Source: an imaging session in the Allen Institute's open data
# Inhibitory neurons of visual cortex keep signalling stationary stripes for seconds

Turn a pattern of stationary stripes through half a circle and its orientation is what it was before. At most, the light and dark bars have changed places. Inhibitory neurons in mouse visual cortex might be expected to ignore this, since many of them are broadly tuned and are thought to pool the activity of their neighbours. In this mouse, 232 of 441 inhibitory neurons told one such pair of patterns apart, and they went on doing so for as long as the stripes were shown. That is somewhat more cells than told the two orientations apart, and the difference was laid out as a gradient across the imaged patch of cortex. Yet only 24 cells separated a second such pair.

The recording comes from the opening stage of training, in which the mouse went from not licking for water to collecting it promptly within about five minutes. The visual responses of its inhibitory cells were there before it began to drink. What moved the cells most was whether the animal was running.

## The circuit and the experiment

Inhibitory neurons, which release GABA, control when and how strongly the excitatory cells of the cortex fire. Parvalbumin cells inhibit cell bodies, somatostatin cells inhibit dendrites, VIP cells mostly inhibit other inhibitory cells, and layer 1 has types of its own. Here all these classes were targeted together with the calcium indicator jGCaMP8s, so no cell's class is known.

The mouse was a female aged three and a half months, head-fixed and free to run on a disc. A two-photon microscope followed a column of primary visual cortex 400 µm wide, at eight depths from 40 to 320 µm, about eleven times a second. This spans layers 1 to 3 and may touch layer 4. Activity is given as ΔF/F, the percentage by which a cell's fluorescence exceeds its baseline.

For 15 minutes the mouse faced a stationary grating that turned by a right angle every 6 to 12 seconds, 122 times in all. A 5 µl drop of water followed each change by about 0.15 s, whatever the mouse did. There were four gratings: 0° and 180° shared one orientation, and 90° and 270° shared the other. The published protocol uses full-screen black and white bars, and describes those of the next training stage as having an edge at the centre of the screen (Groblewski et al., 2020). A half turn would then swap black and white. I assume that it did so here, although the images themselves were not available.

## 1. Half the cells separate two gratings of one orientation, for seconds on end

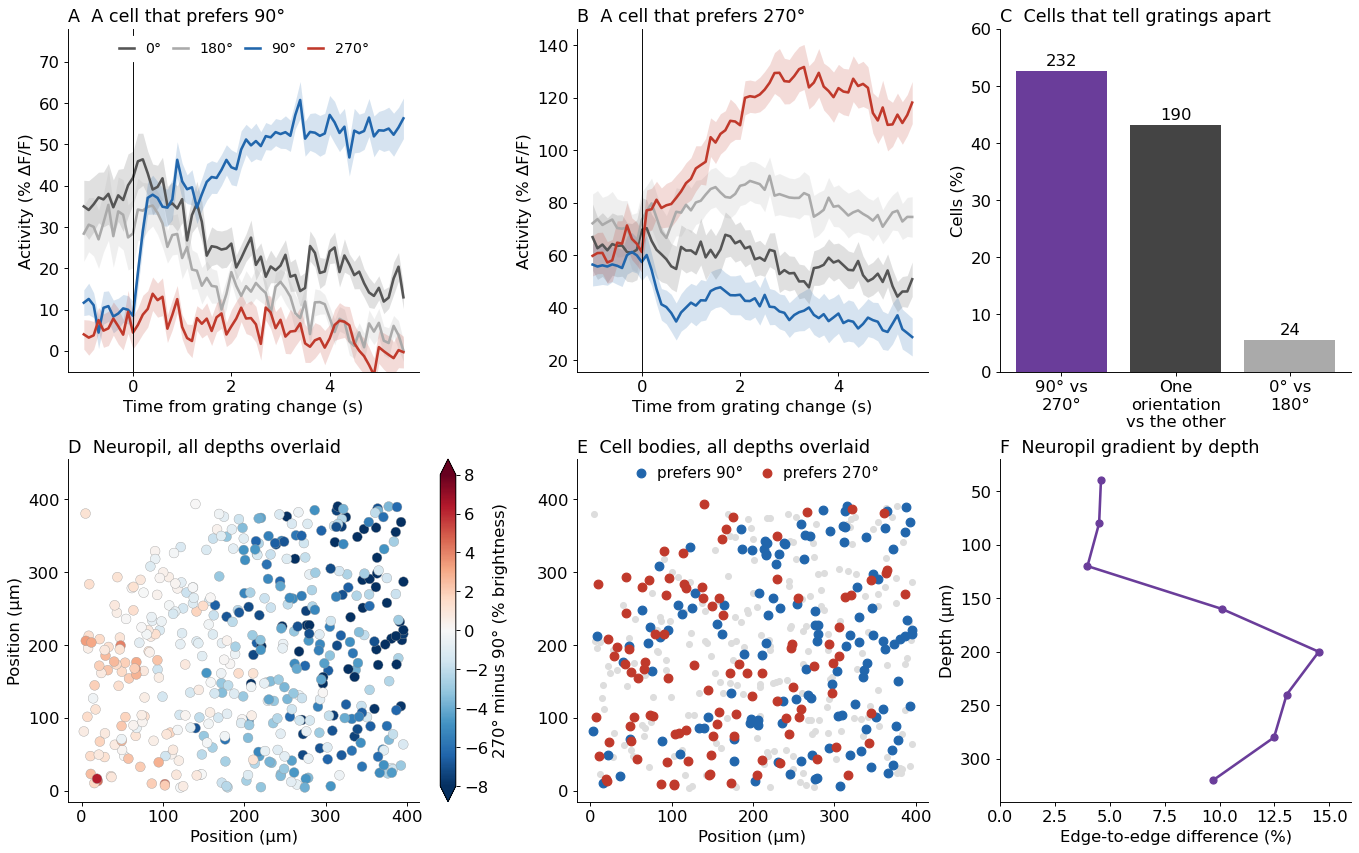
*Figure 1. A, B: two of the most selective cells (mean and standard error). C: numbers of cells that distinguished gratings 3.5 to 5.5 s after a change. D–F: how the preference for 90° or 270° was arranged in the tissue.*

Between 3.5 and 5.5 s after a change, with the first response long past, 53% of the cells were at different levels for the 90° and 270° gratings. Of these, 131 preferred 90° and 101 preferred 270°. The typical difference was 23 percentage points of ΔF/F, large beside a mean level of about 33%. Because the preferences ran in both directions, average activity hardly differed between the two gratings. The information lay in which cells were active.

The pattern identified the grating on all 60 presentations of this pair, each judged by a rule learned from other trials. Orientation could be read just as reliably, but somewhat fewer cells carried it: 190, or 43%. So to this population, the 90° and 270° gratings were at least as different as two at right angles.

The mouse ran at the same speed for both, 7.3 and 7.8 cm/s, and a rule learned from its resting trials worked perfectly on its running trials. Nor was the signal borrowed from the neuropil, the mesh of labelled axons and dendrites around each cell. The count was 226 cells with no correction for neuropil and 243 with all of it subtracted.

Once established, the signal did not fade. On the 15 longest presentations it was no weaker at 7 to 8 s than at 4 to 5 s. But it did depend on the stripes being there. Firing estimated from the calcium signal took up the pattern within half a second of the grating's arrival. The pattern then sagged to about 40% of its strength while the mouse drank, recovered by 2 to 3 s, and was lost within half a second when the grating was replaced. A fluorescent remnant lingered for several seconds more, most simply explained by slow clearance of calcium.

Parvalbumin cells are known to be broadly tuned to moving gratings, yet they receive their strongest connections from excitatory cells that respond as they do (Znamenskiy et al., 2024). A likely explanation here is that each interneuron's inputs are unevenly balanced between light and dark at its place in the visual field. That would give it a steady drive set by the bar covering that place, even if it pooled over all orientations. It also means that some apparent orientation preference in this session may really be a preference for local light or dark.

## 2. The preference forms a gradient across the cortical column

The inhibitory neuropil showed an orderly map (Figure 1D). Along one edge of the field it was about 1% brighter for 270°, and along the opposite edge about 6% brighter for 90°. The same gradient appeared at all eight depths, and it changed sign at nearly the same place in each, 75 to 150 µm from the edge. From edge to edge it amounted to 4–5% of brightness at depths of 40 to 120 µm, and 10–15% at 160 to 320 µm.

Cell bodies followed the map loosely. Among selective cells, 33% preferred 90° in the 100 µm strip on one side and 78% did so on the other. Position accounted for 53% of the variation in neuropil preference but only 8% of that between cells. Where the neuropil clearly favoured 90°, a fifth of the selective cells favoured 270°. Neighbouring interneurons thus share a bias while keeping preferences of their own.

Stray light from the screen is an unlikely cause. The gradient took about half a second to build, was stronger during running, and differed fivefold in absolute size between two depths imaged at the same instant. Changes in blood flow might contribute, but the cell bodies kept their gradient with all neuropil subtracted.

Visual cortex contains a map of the visual field, so the simplest reading is that this is the imprint of the bars on that map, with one side of the column looking at a light bar and the other at a dark one. Mouse visual cortex also has patches dominated by responses to light or to dark (Tring et al., 2022), which could contribute. Receptive fields were not mapped, so the two cannot be separated.

The other pair of gratings behaved quite differently. Only 24 cells distinguished 0° from 180°, the population identified them on 80% of trials, and the neuropil showed no comparable gradient. Perhaps those bars happened to fall so that swapping them changed little for this patch of cortex. Alternatively, if they were the vertical pair, eye movements may have blurred them, since head-fixed mice shift their gaze mostly sideways (Zahler et al., 2021). That should make responses to this pair much more variable from trial to trial, however, and their variance was only about 6% greater. The asymmetry remains unexplained.

## 3. Running raises nearly the whole population

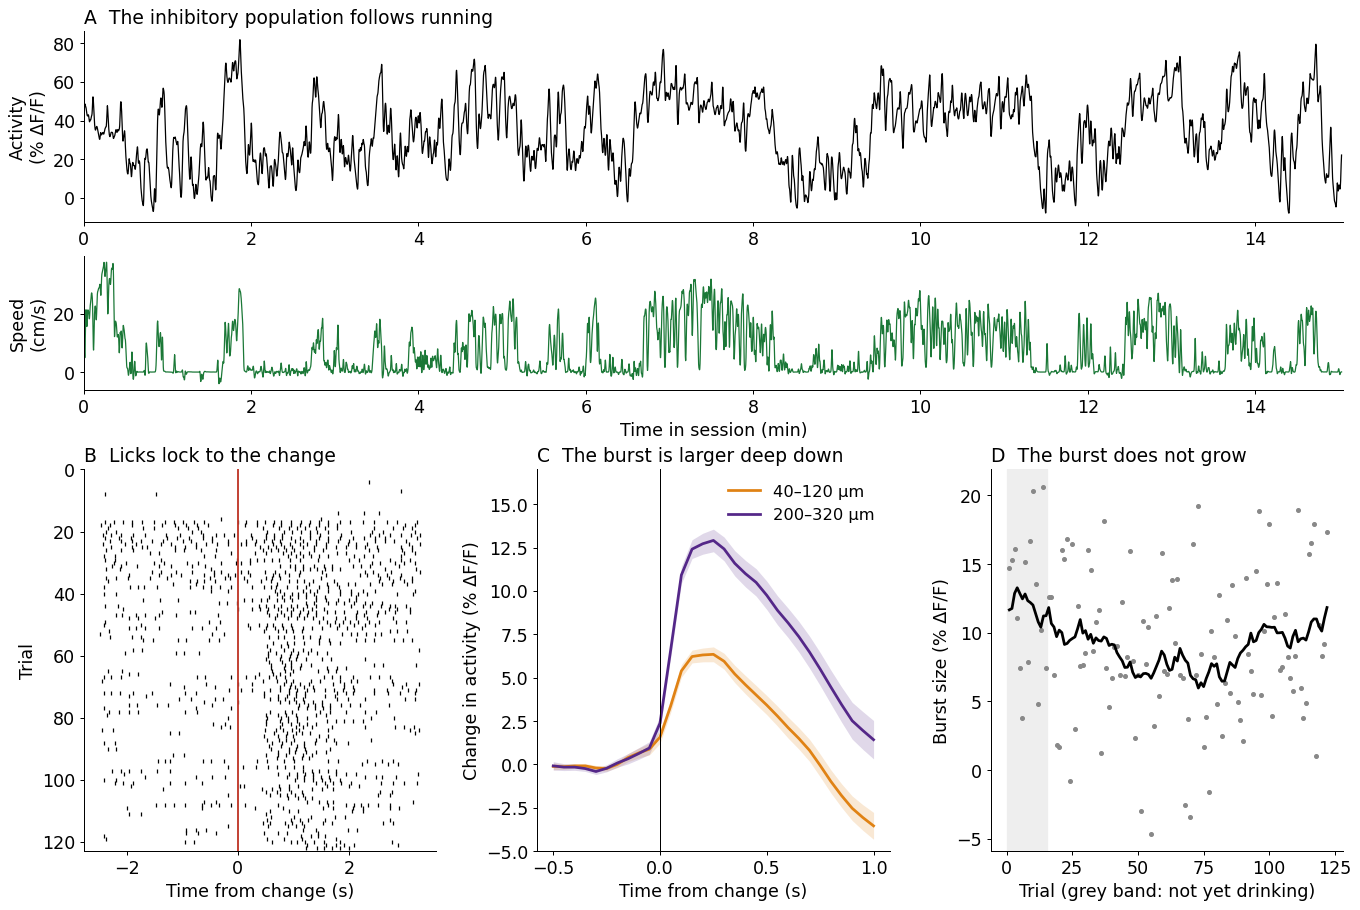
*Figure 2. A: mean activity of all cells, with running speed below. B: every lick around every change. C: the response to a change in shallow and deep cells. D: its size on each trial, with a moving average.*

The stripe pattern rode on a large common signal. Mean activity was 18% when the mouse stood still and 49% when it ran. Activity rose with speed in 355 cells (80%) and fell in only 13. Most of the rise came with simply getting going: the population reached 43% at 5 to 10 cm/s and only 54% above 20 cm/s. The deepest cells were the least affected, with a median correlation with speed of 0.19 at 320 µm against 0.37 above.

This agrees with the finding that locomotion recruits VIP, somatostatin and parvalbumin cells alike when there is something to see (Pakan et al., 2016). Movement of the brain is a poor explanation, since it should dim about as many cells as it brightens.

The cells also rose and fell together when the mouse was at rest. With the effect of the gratings set aside, the typical correlation between two cells was 0.30 at rest and 0.13 during running. At rest it hardly depended on distance: 0.31 for cells within 60 µm of each other across the cortex, and 0.28 for those over 250 µm apart. The cells that took most part in these resting swings tended to be those most driven by running (correlation 0.60). A shared arousal input that wanders at rest and stays high during running would produce this. No pupil measurements were available to test it.

## 4. A change of grating sets off a burst, strongest in the deeper cells

Each change produced a brief rise in 338 cells (77%) and a fall in only about 20. The rise began within 0.1 s, before the water arrived, and peaked at about 0.25 s. It averaged 9 points of ΔF/F and appeared on 116 of the 122 trials. Even with all surrounding neuropil subtracted, 261 cells kept it.

The burst averaged 12 points at 200 to 320 µm, where 85% of cells joined in, and 6 points at 40 to 120 µm, where 66% did. This is much the same depth profile as the neuropil map. Both would be expected if deeper interneurons receive more of the visual drive ascending from layer 4.

Running did not enlarge the burst, which was 8.3 points on running trials and 8.6 on resting ones. The lasting difference between 90° and 270°, by contrast, was nearly twice as large during running as at rest, and time in the session did not account for this. Across cells, those with the clearest bursts tended to follow running least (correlation −0.37). Interneurons therefore seem to differ by degrees in how they weigh vision against the animal's state.

## 5. The mouse's behaviour changed, and the burst did not grow

Through the first 15 changes the mouse barely licked. Steady licking began abruptly, 115 s after the first grating appeared. This need not mark learning, since the protocol also uses this session to find the best position for the water spout (Groblewski et al., 2020). For the next 20 trials the mouse licked much of the time, 2.6 times a second even before a change. From trial 37 onward that rate fell to 0.8, while licking after a change stayed high, at 3.7 a second. The first lick typically came 0.57 s after the change. This was prompt collection, but it does not show that the mouse was using the grating, because it could also have heard or felt the water arrive.

Had the burst come to signal reward, it might have been expected to grow. Instead it measured 12.3 points before the mouse began drinking and 8.5 from trial 37 onward. The drop was not a steady trend, as the last 28 trials averaged 10.5. The distribution of the burst across cells was largely preserved. Early and later patterns correlated at 0.87, near the low end of the range of 0.85 to 0.94 found among later trials alone.

The lasting pattern was present from the start too: a rule learned on later trials identified the orientation on all of the first 15. The difference between 90° and 270° was then only about half its later size, even comparing rest with rest, although just seven of those early trials showed this pair.

These responses thus appear to be properties that the circuit brought to the task, even if their strength varied. Fifteen minutes says nothing about slower plasticity over the following days.

## 6. Inhibitory activity falls when a running mouse pauses to drink

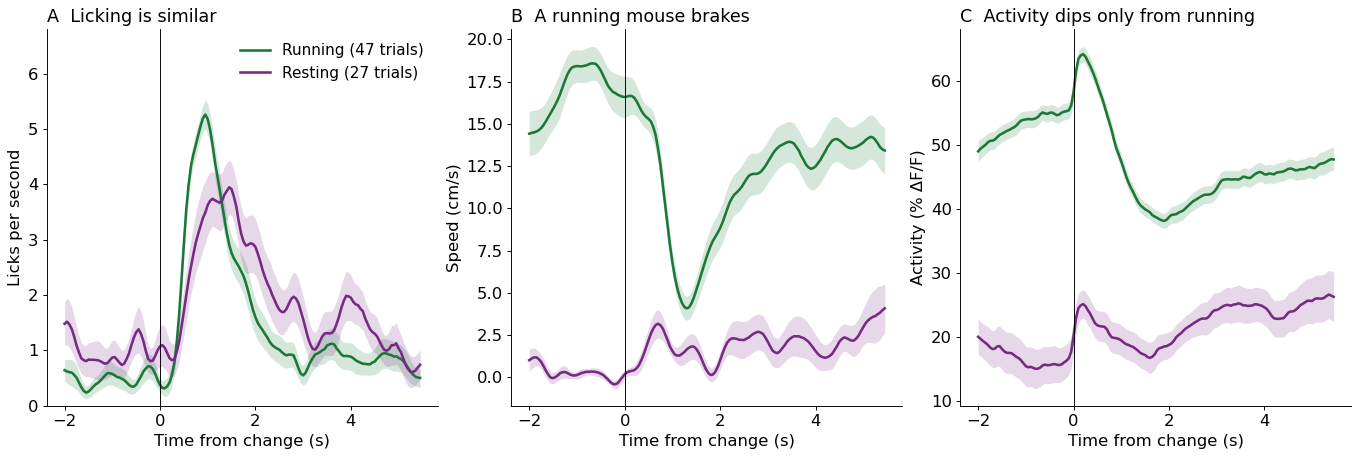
*Figure 3. Licking, speed and mean activity from trial 37 onward, split by whether the mouse was running or resting before the change.*

Reward is known to excite most VIP cells across the cortex early in learning (Szadai et al., 2022). In this mixed population, the main event during drinking was a fall. On the 47 later trials that found the mouse running, it braked from 18 to 5 cm/s. Mean activity passed through its burst and then, at 1.3 to 2.2 s, lay 16 points below its starting level of 55%. A fall occurred on 46 of the 47 trials, with 295 cells falling and 28 rising. Moments of equal speed and activity between changes were followed by no such drop.

On the 27 resting trials the mouse licked almost as much, yet mean activity ended 2 points above its starting level, with 24 cells rising and 27 falling. Water and licking alone therefore did not broadly excite these cells, although a reward response in a small subgroup could be hidden among them. Suppression is harder to rule out, since activity started at only 16% and had little room to fall.

Withdrawal of the running drive is the obvious mechanism. The dip was deeper when the mouse nearly stopped than when it kept going at about 10 cm/s, 18 points against 13. But slowing is not the whole answer. The usual relation between speed and activity predicted only half of the dip, and the few similar slowdowns between changes brought almost none. My guess is that turning to drink also interrupts the aroused state that accompanies running. The new grating might also transiently suppress that state's effect. Since every change brought water, these possibilities cannot be told apart.

## 7. A small group is most active when the stripes are gone

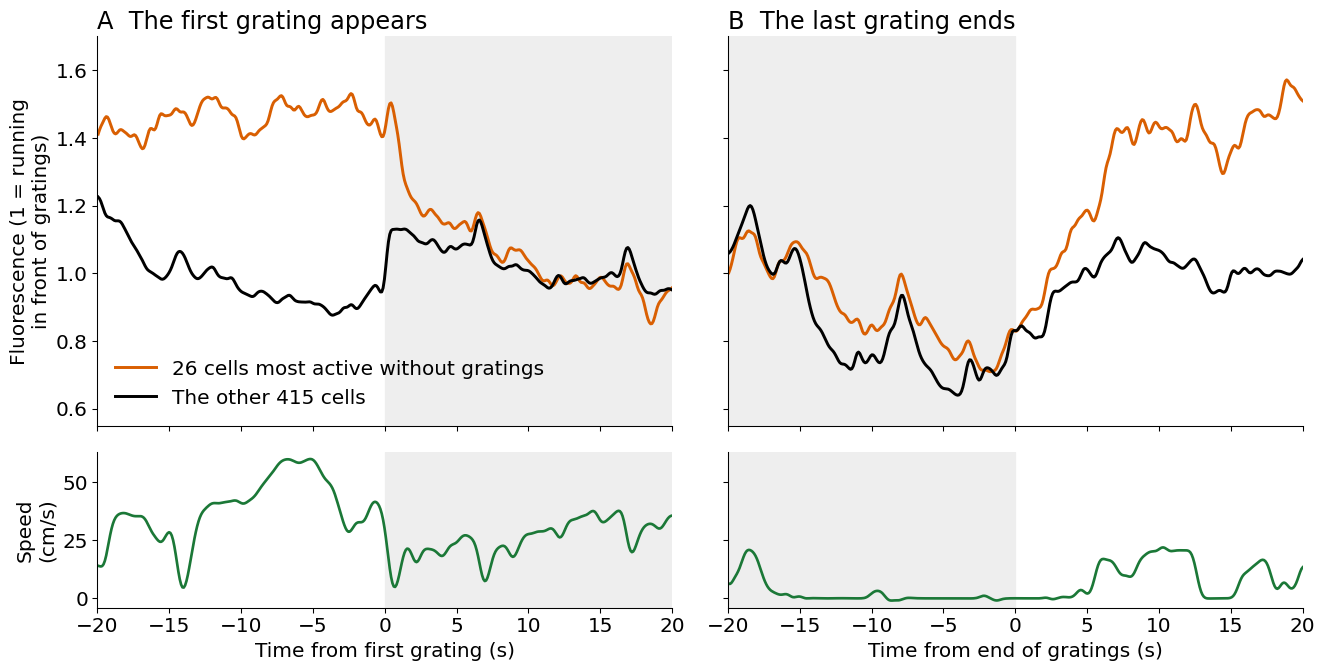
*Figure 4. Median fluorescence of the 26 cells that favoured the periods without gratings, and of all others. Shading marks the gratings. The group was chosen for its high activity at both ends of the session.*

The recording included 20 s before the first grating and 20 s after the last, when the screen was presumably blank. Over the final 12 s of the first period, 42 cells were more active than in any equally long stretch of the task, and over the final 12 s of the second, 74 were. Twenty-six cells did this both times, where chance overlap would give seven. Across the whole population, a cell's preference for the blank screen at the start predicted its preference 15 minutes later (correlation 0.56), which steady drift would not produce.

In both periods these 26 cells were about 40 to 45% brighter than during running in front of gratings. Choosing them for their brightness inflates that figure, but cells picked in just one period were still 20 to 30% brighter in the other. Speed does not explain this, since the mouse averaged 46 cm/s in one period and 11 cm/s in the other. When the first grating appeared, 24 of the 26 dimmed within seconds, while most other cells brightened. When the last grating ended there was no sharp rebound. They climbed over about six seconds, reached a plateau as the mouse began to run, and sagged when it paused.

They thus behave like cells driven by running and held down by contrast. VIP cells are known to act this way, probably through mutual inhibition with somatostatin cells, which prefer high contrast (Millman et al., 2020). That identity is a guess, and the finding rests on just two transitions.

## What this column of cortex was doing

In this one mouse, inhibitory activity combined three things: a common level set by the animal's state, a brief burst whenever the image changed, and a lasting, cell-specific pattern that grew with running and probably depended on where the bars lay. The last is easy to miss, because it nearly cancels in the population average and would be blurred by pooling gratings of equal orientation. If the calcium signal reflects GABA release, then excitatory cells viewing a still scene sit under a pattern of inhibition that is itself shaped by that scene, several seconds after anything on the screen has moved.

